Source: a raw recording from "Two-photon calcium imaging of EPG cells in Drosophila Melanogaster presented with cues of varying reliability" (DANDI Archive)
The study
The authors image head-direction (EPG) neurons in head-fixed Drosophila walking on an air-supported ball, with visual and/or wind cues, and ask how cue reliability shapes the head-direction signal and how cues are combined and learned.

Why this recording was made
It is one of several flies shown a bright stripe in closed loop with changing gain; this clip was not chosen for what it shows. Adult female, fly 16, 60D05/GCaMP7f; GCaMP7f brightens with calcium, a proxy for activity. The protocerebral bridge runs across the frame; each half maps the full circle of directions. Top: fluorescence, mean of 12 planes, so depth is lost. Bottom: same view, rise above each pixel's 20th percentile in the clip; steady signal is removed and leftover brain movement can appear. 183 frames, 0 to 59.46 s, about 0.33 s apart, each averaging 3 volumes; rigid motion correction, smoothing, fixed contrast. Normal gain until 19.8 s, then inverted gain (stripe moves the wrong way when the fly turns). Ball heading is listed every 1.5 s; the stripe is not shown. Scale not recorded; the picture may be rotated or mirrored.

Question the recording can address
How is EPG activity distributed along the bridge over time, and does it relate to the fly's turns before and after the gain switch?

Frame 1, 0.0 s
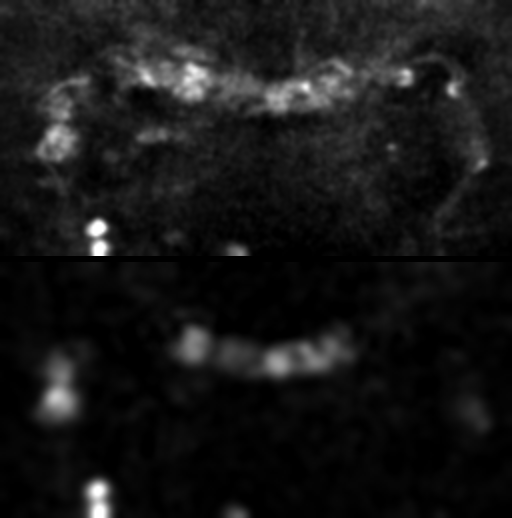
The EPG neurons are the fly's internal compass. As known from other work, each has dendrites in one sector of the ellipsoid body and an axon in one bridge glomerulus, and recurrent excitation with broad inhibition keeps a single patch, or bump, of neurons active. Because alternate sectors project to opposite halves of the bridge, that one bump appears twice, once per half. Turning signals, carried largely by PEN neurons, push it around the ring, while visual inputs through ring neurons anchor it to landmarks by plastic inhibition. Inverting the gain will set these two influences against each other, because the stripe will move the wrong way when the fly turns.

The compass is already active under normal gain. GCaMP7f is raised in glomeruli on both sides of the midline and at one lateral tip, with only a faint rise at the other. Since each half repeats the circle, its medial and lateral ends represent neighbouring directions, so this is probably one bump lying across the wrap point rather than several competing headings. Some bright bridge tissue vanishes in the lower view, so its signal is near baseline. The intense round spots beyond the bridge may be EPG cell bodies. One frame cannot show whether the bump follows turns.

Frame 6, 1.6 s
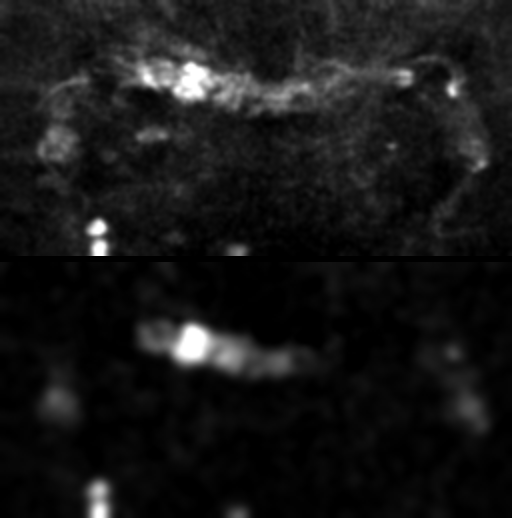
The compass bump is moving around its ring under normal gain, in step with a turn. In the half whose lateral tip was brighter at the start, that tip fades while activity builds in a glomerulus nearer the midline and then recruits its lateral neighbour. In the other half, the medial glomeruli dim, starting with those farthest from the midline, and the lateral tip brightens. Both copies are therefore sliding the same way along the bridge, leaving one end of each map and re-entering at the other, which supports the single wrapped bump proposed earlier.

The ball record shows the fly turning 89° in the positive direction between the readings at 0 and 1.5 s, and the bump's centre moves about 60° over the same time. The compass thus follows the turn, though by less than the full angle. PEN neurons, which in other work are excited by turns in one direction and drive their EPG partners one step ahead (PMC5440168), probably push it, but under normal gain the stripe would pull the same way. The strongest gain in the leading glomerulus comes after 1.0 s, and GCaMP7f decay may leave a trailing edge.

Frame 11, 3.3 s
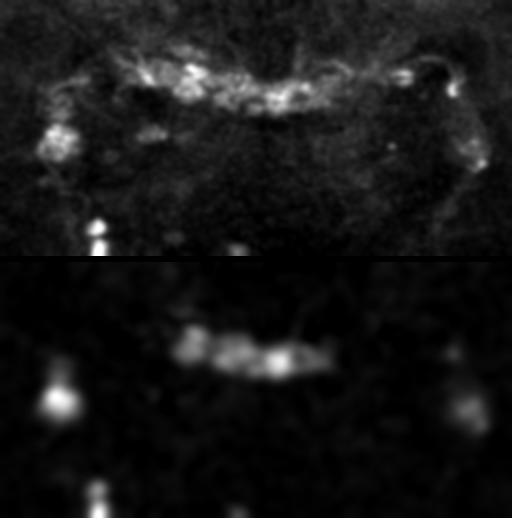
The compass bump holds still for about 0.7 s, then reverses toward the wrap point it occupied at the start, as the fly turns back. Until 2.3 s the same mid-half glomerulus keeps the peak. By 2.6 s its calcium has dropped sharply while activity near the midline and at that half's lateral tip rises. By 3.3 s those two sites lead, and activity extends across the midline into the other half. Paired gains at the medial and lateral ends again fit one wrapped bump, and the other half's lateral tip stays modestly active.

Heading falls by 90° between the readings at 1.5 and 3.0 s, undoing the first turn, so a negative turn moves the bump this way and a positive one moved it the other way. The lead shifts by two to three glomeruli, but the centre of activity moves only about 40°, because the glomeruli between the old and new leaders stay active. I cannot separate a fast slide from a partial jump. Most likely the PEN population for the opposite turn now dominates, with inhibition silencing the old peak, while the stripe pulls the same way. Activity is now spread over more glomeruli with a lower peak.

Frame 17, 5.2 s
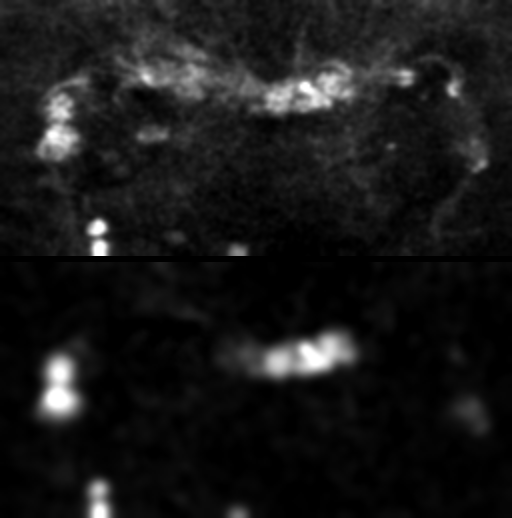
The compass bump pauses for about 1.3 s, then resumes the direction of its last move, crossing further over the midline while strengthening and narrowing. Until 4.6 s the same glomeruli near the midline and at one lateral tip lead, with only modest fluctuation, so the network holds a broad bump of moderate height. At 4.9 s the trailing mid-half glomerulus fades. By 5.2 s calcium surges in the medial glomeruli of the other half, while at the leading lateral tip the next glomerulus inward joins in. The opposite tip dims slightly. Both copies therefore advance by about one glomerulus together, as expected for one wrapped bump.

The pause matches a fly that is barely turning: heading changes by only 4° between the readings at 3.0 and 4.5 s. In other work EPG bump amplitude grows with turning speed (PMC5440168), which fits the broad, flatter state. The surge has no such match. Heading is still within a few degrees of its 4.5 s value at 6.0 s, so either the fly made a quick turn out and back between readings, or the bump shifted for another reason, such as noise drift in the ring.

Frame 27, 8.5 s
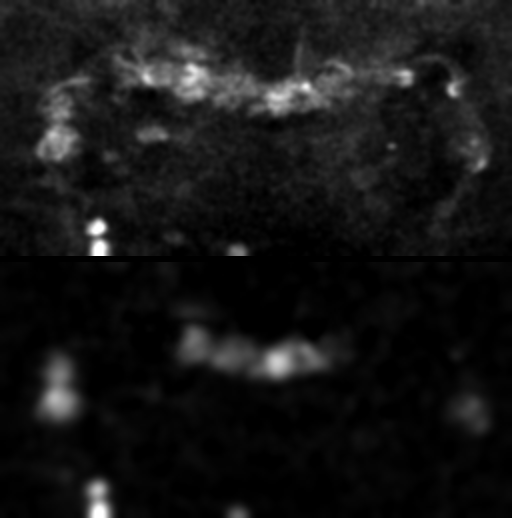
The compass bump fails to keep advancing: it slips back by about one glomerulus or less, weakening and broadening into a state much like the one before the 5.2 s surge. The glomerulus farthest past the midline, just recruited, loses most of its calcium by 5.9 s, and its partner at the opposite lateral tip, the inner of the two active there, dims too. By 6.9 s activity reaches back to the mid-half glomerulus on the other side. At 7.5 s this reverses, then the backward spread returns and is clearest at 8.5 s, with the peak beside the midline. Both copies again change together.

The later wavering follows the fly's turns. The bump edges forward at 7.5 s as heading goes from -3° to -23°, and slips back again as the fly turns the other way, toward +23° at 9.0 s. The first retreat, before 6.0 s, has no net turn to explain it. The peak drops by 6.5 s, recovers by 7.5 s and drops again by 8.5 s, so EPG firing itself is varying, rather than one burst fading with the sensor. A weaker peak probably relaxes inhibition and lets the trailing neurons back in.

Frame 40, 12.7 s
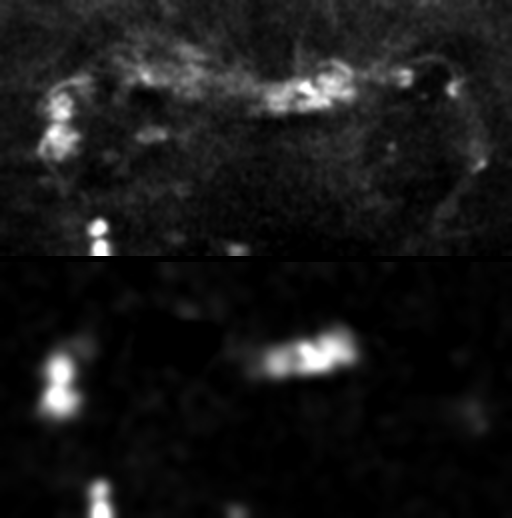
The compass bump slips back for a further 1.5 s, then advances across the midline in two bouts. From 9.1 s the mid-half glomerulus brightens past its neighbours, and at 10.1 s it leads the whole bridge while the opposing lateral tip is at its dimmest. By 10.8 to 11.1 s it is nearly silent and activity has moved into the other half's medial glomeruli. The bump retreats by 12.1 s, then surges by 12.7 s to its strongest, narrowest form of this interval. The partner copy agrees: both glomeruli at one lateral tip intensify, while the opposite tip dims.

The backward slip fits the fly's positive turn to +23° at 9.0 s, and the first advance fits the turn that follows, 47° in the negative direction by 10.5 s and a further 23° by 12.0 s. The compass therefore follows heading with a lag of some tenths of a second. The 12.1 s retreat and the second surge are finer than the 1.5 s readings can resolve. Advance, strengthening and narrowing occur together, as they did at 5.2 s. Probably PEN drive and the stripe together boost the leading EPG neurons, and broad inhibition clears the trailing glomeruli, which drop to baseline.

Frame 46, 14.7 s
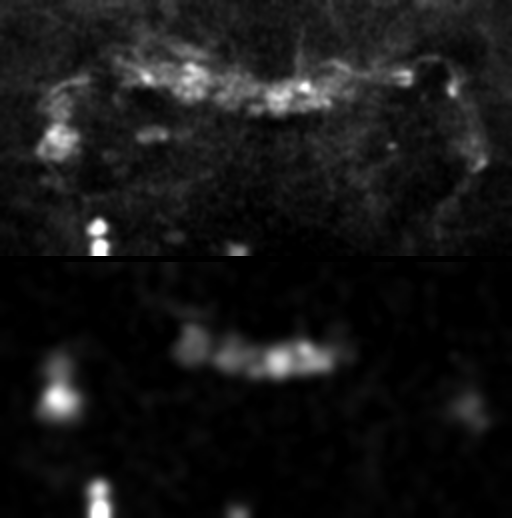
The compass bump retreats again, losing about one glomerulus of its advance while weakening and broadening. It stays compact until 13.4 s, though already dimming at its front. By 14.0 s the peak has shifted back to the glomerulus beside the midline, and a mid-half glomerulus on the trailing side has switched on. By 14.7 s that trailing activity is stronger, and the glomerulus farthest past the midline is faint. The other copy agrees: the inner of the two active glomeruli at one lateral tip fades while the outer stays strong, and the opposite tip rises faintly.

The fly had turned 37° in the positive direction between the readings at 12.0 and 13.5 s, and positive turns have moved the bump backward so far, so this retreat fits a counter-turn followed with a short delay. PEN drive and stripe motion agree under normal gain and cannot be separated here. The peak weakens before the trailing side is recruited, so falling EPG output probably also relaxes the broad inhibition and lets neighbouring neurons fire again. At 14.0 s the far trailing glomerulus outshines the next one toward the midline, so the flank does not simply slide back.

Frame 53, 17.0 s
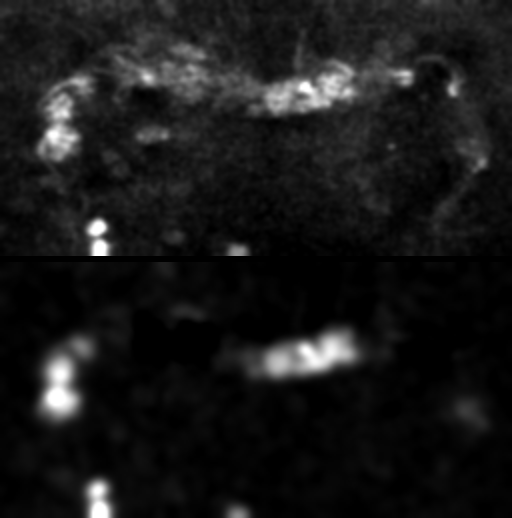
The compass bump advances across the midline again in two bouts, and this time it keeps most of its gain between them. At 15.0 s the trailing mid-half glomerulus is still active. By 15.4 s it has almost gone quiet while the other half's medial glomeruli surge, and by 15.7 s the bump is compact. At 16.3 to 16.7 s its calcium sags, and only a faint haze returns on the trailing side. By 17.0 s the glomerulus farthest past the midline is strong, and at the partner lateral tip a third glomerulus, further inward, joins the two already active. Both copies thus move together, by one glomerulus or slightly more.

The fly is now turning in the negative direction, from -25° at 15.0 s to -54° at 16.5 s, and the bump's centre moves about 55° in the direction that negative turns gave before. The compass tracks this turn. The trailing neurons lose most of their signal within one frame step, faster than the roughly 0.28 s half-decay of GCaMP7f measured in other fly neurons (PMC10060165) would comfortably allow after firing stops, so inhibition probably shuts off their firing outright.

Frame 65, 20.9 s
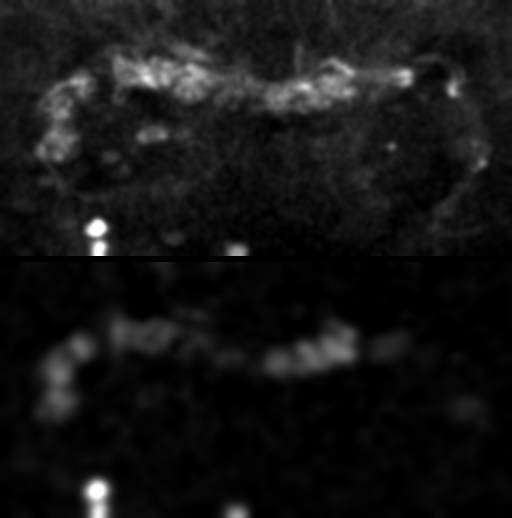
The compass bump finishes its advance and holds strong and narrow, then weakens into a broad state around the gain switch. Between 17.0 and 18.3 s the trailing glomerulus beside the midline dims while those farther across strengthen. In the partner copy, the lead passes inward from the outermost glomerulus at the lateral tip, so both copies complete the same small step and stay there to 18.9 s. The step follows the continuing negative turn, which reaches -78° at 18.0 s and then slows.

Calcium is already falling at 19.6 s, just before the gain inverts, so the switch cannot have started this decline. By 20.3 s faint activity appears just ahead of both copies, and by 20.9 s it spans much of one half while the peaks keep fading. Earlier weak states spread mainly backward. The fly is still turning slowly in the negative direction, from -94° at 19.5 s to about -110°, and under normal gain that turn would carry the bump forward, whereas the inverted stripe should now pull it back. The forward spread therefore fits self-motion drive better than the stripe, but it is small, and falling EPG output that relaxes the broad inhibition could also allow it.

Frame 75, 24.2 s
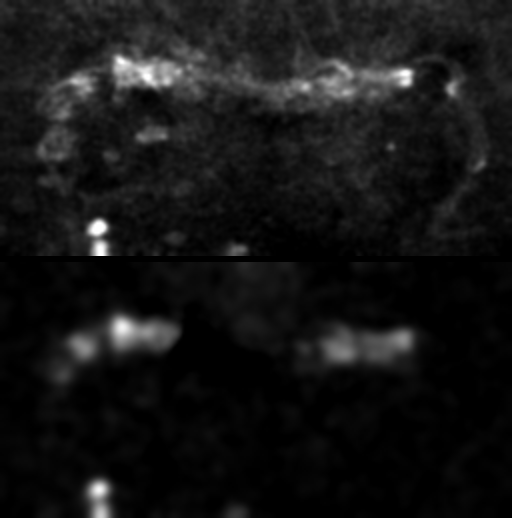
The compass now moves opposite to its earlier relation with the fly's turns, so the inverted stripe appears to be steering it. Between the readings at 21.0 and 24.0 s the fly turns about 139° in the positive direction. Under normal gain such turns pushed the bump backward; here it advances about 60°, the direction in which the inverted stripe should move. The advance is less than half of the turn so far, so PEN input may be resisting, or the bump may be lagging.

The network stays a single bump. By 21.6 s the EPG glomeruli around the midline have largely fallen silent while both peaks strengthen, as if renewed output restored broad inhibition. Both copies edge forward by 22.5 s, slip back slightly by 23.5 s, then move clearly by 24.2 s. In one half the lead jumps from near the lateral tip to a mid-half glomerulus about two positions inward, and in the other, activity extends laterally as the medial flank fades, a shift nearer one glomerulus. The slip could reflect the two drives pulling apart. The new leaders were already faintly active at 20.9 s, so that forward spread probably reflected partial recruitment of the next headings.

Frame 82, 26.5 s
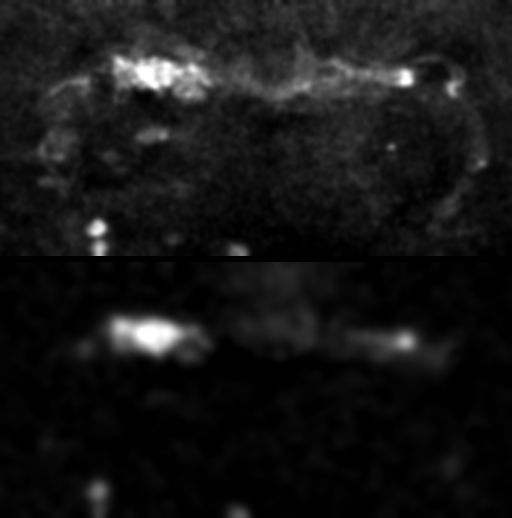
The compass bump completes its step, by about one glomerulus in each half, then holds still at high strength. By 24.8 s the lead has passed inward to the next mid-half glomerulus and the trailing lateral one is nearly silent. In the other half the medial flank fades, leaving the peak farther laterally. Both copies thus still report one heading under inverted gain. Its whole advance since the positive turn began is now about 100°, roughly two thirds of that turn, with the last part arriving up to about a second late.

The new leader is intense by 25.2 s and stays so to 26.1 s with little displacement. The fly is hardly turning, changing heading by only 6° between 24.0 and 25.5 s, so the steady bump matches a steady heading. Bump strength therefore need not track advance or turning; walking straight could do this. The second copy stays weaker, perhaps because its glomeruli start from a higher baseline. A faint glomerulus ahead of the leader at 24.8 and again by 26.5 s may be early recruitment, but similar midline haze makes brain movement possible.

The round spots dim as the trailing glomeruli fall silent, weakly supporting their being EPG cell bodies.

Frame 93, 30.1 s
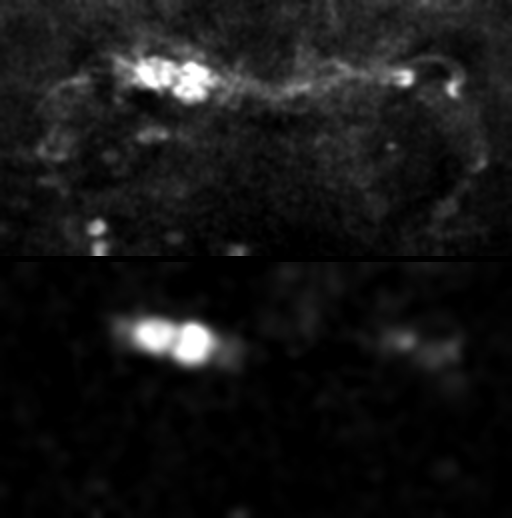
The compass bump rocks across about one glomerulus, then presses forward in the direction of its earlier advances. At 27.1 s the EPG glomerulus ahead of the leader surges to match it while the trailing lateral one fades. By 28.1 s the pattern reverses: the new recruit is nearly silent and the trailing glomerulus is active again. Recruitment returns by 28.7 s, total activity dips at 29.4 s with little movement, and by 30.1 s the forward glomerulus leads, with its next neighbour faintly on.

The other copy, though dimmer, withdraws medially at 28.1 s and extends laterally by 30.1 s, so the network still reports one heading. The firm activation ahead makes the faint signal at 26.5 s more likely early recruitment than brain movement.

The first push fits the inverted stripe again: the fly turns 45° in the positive direction by 27.0 s and the bump goes forward. The second does not. Heading falls by 31° between 28.5 and 30.0 s while the bump advances by a similar amount, the direction that self-motion alone would give. Turn-driven PEN input may therefore win at times, or the bump may drift; one mismatch cannot decide.

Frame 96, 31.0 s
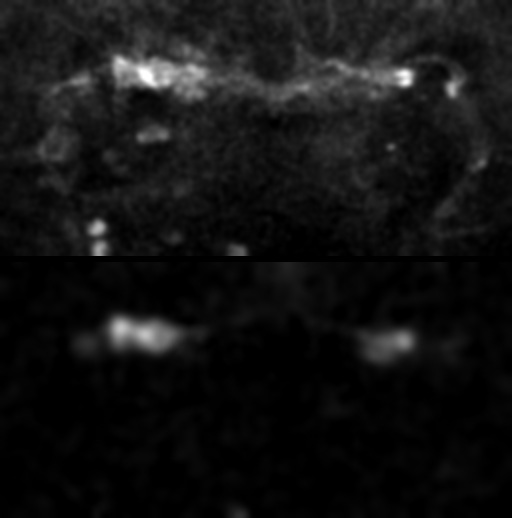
The compass bump reverses, giving back the advance of 30.1 s and about one glomerulus in all, so that push was brief. By 30.4 s the EPG glomerulus on the lateral, trailing flank of the brighter copy has switched on while the former leader is already dimming. By 30.7 s the two more lateral glomeruli dominate, and by 31.0 s the old leader is almost silent, with faint activity one step further out. In the other half, the lateral flank fades as medial activity grows, so both copies slide together.

New neurons join before the old ones go quiet, which fits a continuous slide. The old leader fades over about 0.9 s, partly through GCaMP7f decay, though inhibition probably stops its firing. The brighter copy weakens overall while the other strengthens modestly, so their amplitudes converge. Different baselines between glomeruli could explain this without unequal drive to the two halves.

The ball record shows only a slow change here, but the fly had just turned 31° in the negative direction by 30.0 s. Under inverted gain that turn should move the stripe so as to pull the bump back, so this may be a delayed visual correction of the advance. With readings 1.5 s apart, that remains a guess.

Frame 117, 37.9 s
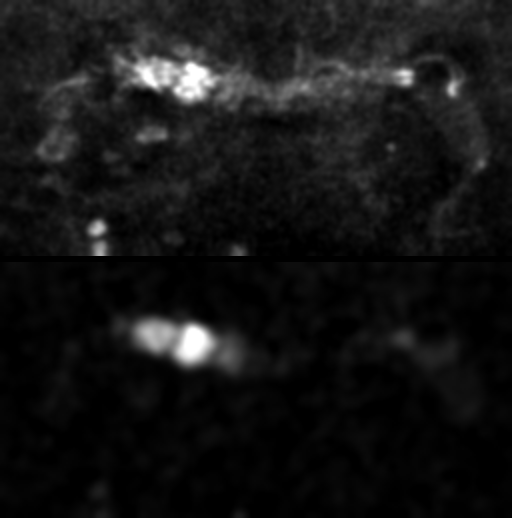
The compass bump makes one brief excursion, falls back, fades almost to baseline, then returns strongly at a new position. At 32.3 to 32.7 s the EPG glomerulus ahead of the brighter copy's leader surges to full strength, and by 33.3 s the bump is back where it was. By 34.6 s activity has slid backward, toward the brighter copy's lateral tip and medially in the other half. Everything then dims together, and by 36.6 s only traces remain. By 37.9 s the brighter copy is intense and compact, its peak one to two glomeruli ahead of its 33.3 s position. The other copy is faint but extends laterally, consistent with the same heading.

Between 33.0 and 34.5 s the fly turns 84° in the positive direction. The bump first moves the way self-motion would push it, against the stripe, and loses strength as the two cues disagree. It then reappears about 90° further forward, where the inverted stripe should have moved it. PEN drive may have acted first and visual input reset the bump afterwards. Heading stays within 7° from 34.5 to 37.5 s, so the collapse comes while the fly hardly turns and may reflect low drive rather than conflict. The traces do not prove silence, since the lower view removes baseline.

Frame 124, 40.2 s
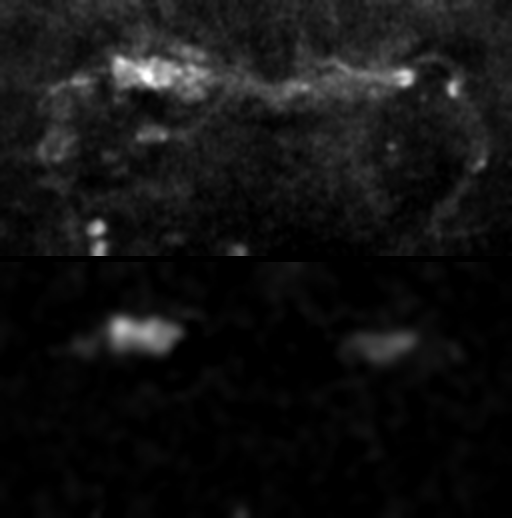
The compass bump reverses, first losing strength almost in place and then sliding back by one to two glomeruli. From 37.9 to 38.6 s, calcium in the leading mid-half glomerulus falls until it matches its lateral neighbour. By 39.5 s that old leader has dropped sharply and the next lateral glomerulus is joining in; by 40.2 s this newcomer leads slightly, with a faint signal beyond it. In the other half, activity leaves the lateral end and strengthens medially, so both copies move together.

The slide follows the inverted stripe rather than the body. Between 37.5 and 39.0 s the fly turns 68° in the negative direction, which under normal gain sent the bump forward; here it goes back by about 70°. Most of that movement comes after 39.0 s, so the visual pull seems to act with a delay of up to a second, perhaps because PEN input opposes it during the turn itself.

Unlike earlier weakenings, the bump stays compact, so inhibition probably still holds its flanks down. The brighter copy dims while the other brightens, as at 31.0 s. A fixed gain difference between halves therefore cannot by itself explain the faint second copy at 37.9 s; differences between individual glomeruli fit better.

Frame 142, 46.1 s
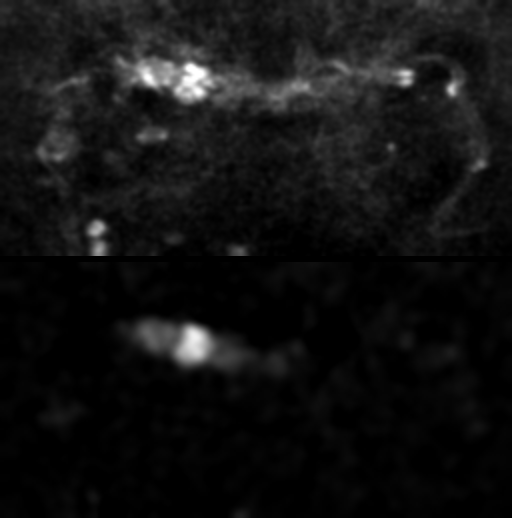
The compass bump slips back a little further, then turns in its advancing direction and slides about two glomeruli, and finally dips and recovers almost in place. At 40.5 to 40.8 s faint activity reaches the glomeruli near the brighter copy's lateral tip. The lead passes to the inner neighbour by 40.8 s, and to the next mid-half glomerulus by 42.5 s, with each newcomer active before its predecessor fades. The other copy moves laterally while dimming, so both copies agree until the second nears baseline at 44.1 s. The fly turns 47° in the positive direction between 39.0 and 42.0 s, so this advance again goes the way the inverted stripe should pull it, somewhat late.

At 43.8 to 45.4 s EPG output falls, most in the trailing glomerulus, apart from a brief recovery at 44.4 s. By 46.1 s the same leader is intense, its trailing neighbour partly returns, and faint activity reaches the midline ahead. Heading changes by only 2° between 43.5 and 45.0 s, so the dip comes while the fly is hardly turning, as expected if its drive is low during a pause.

The bump is back near its 37.9 s position, and the second copy is again almost absent, which supports weak signal in those particular glomeruli over a whole-half gain difference.

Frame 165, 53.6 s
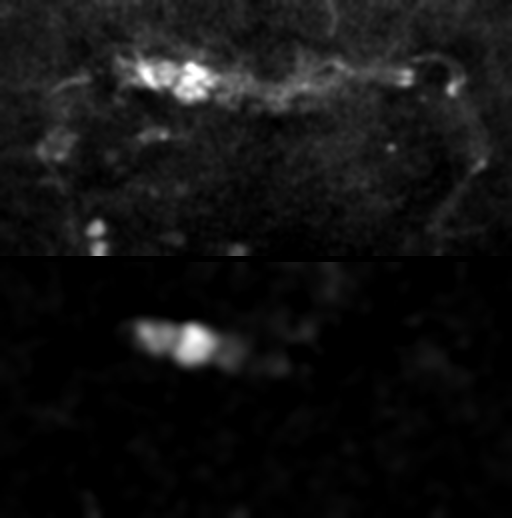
The compass bump jumps briefly backward, fades almost to baseline for about three and a half seconds, then returns in the glomeruli it left. At 47.4 s the leading mid-half glomerulus dims while activity spreads modestly toward the midline. At 47.7 s the bump is broad and about two glomeruli further back, with the other copy shifted to match, and by 48.0 s it has returned. No turn of matching size is recorded. By 49.7 s only a trace of GCaMP7f signal remains; the same glomeruli flicker weakly around 50.3 s, and little is left by 52.6 s. By 53.6 s the same leader is intense again, with its lateral neighbour at about half its level and the next medial one faint. The other copy stays near baseline.

Nearby bridge landmarks and the round spots persist, so focus loss is unlikely. Heading stays within 2° from 49.5 to 52.5 s, so the bump vanishes while the fly is not turning and recovers around the start of the next turn. Excitation probably fell across the network as the fly paused. The stripe should not have moved either, so it could have re-evoked the bump; low-level firing hidden by baseline subtraction could also have kept the heading. The spots' steadiness weakens the suggestion that they follow bump activity, at least in these glomeruli.

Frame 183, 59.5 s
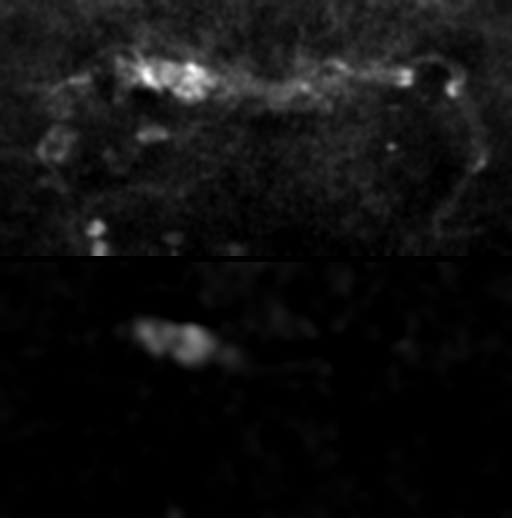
The compass bump slips back by one to two glomeruli, recovers, then collapses and returns to the same heading. By 54.6 s the mid-half leader has lost most of its calcium, while its lateral neighbour leads, and faint activity reaches toward the lateral tip by 54.9 s. By 55.5 s the old leader matches that neighbour again, and it is clearly ahead by 55.9 s. The other half is faint but shifts medially and back with it. Both moves follow the inverted stripe: the fly turns 40° in the negative direction by 54.0 s, just before the slip, and 64° back by 55.5 s, as the bump returns forward.

The bump then dims, and at 58.5 s almost none remains, only faint haze near the midline, yet by 59.5 s the same two glomeruli are active again, at moderate strength. Heading differs by only 9° between 57.0 and 58.5 s, so this collapse too comes while the fly is hardly turning, and an almost unmoved stripe could restore the same position. Subthreshold or baseline-hidden EPG activity could do so as well. Fluctuating overall drive, perhaps stop-and-go walking, probably sets the amplitude, but forward walking is not recorded here.

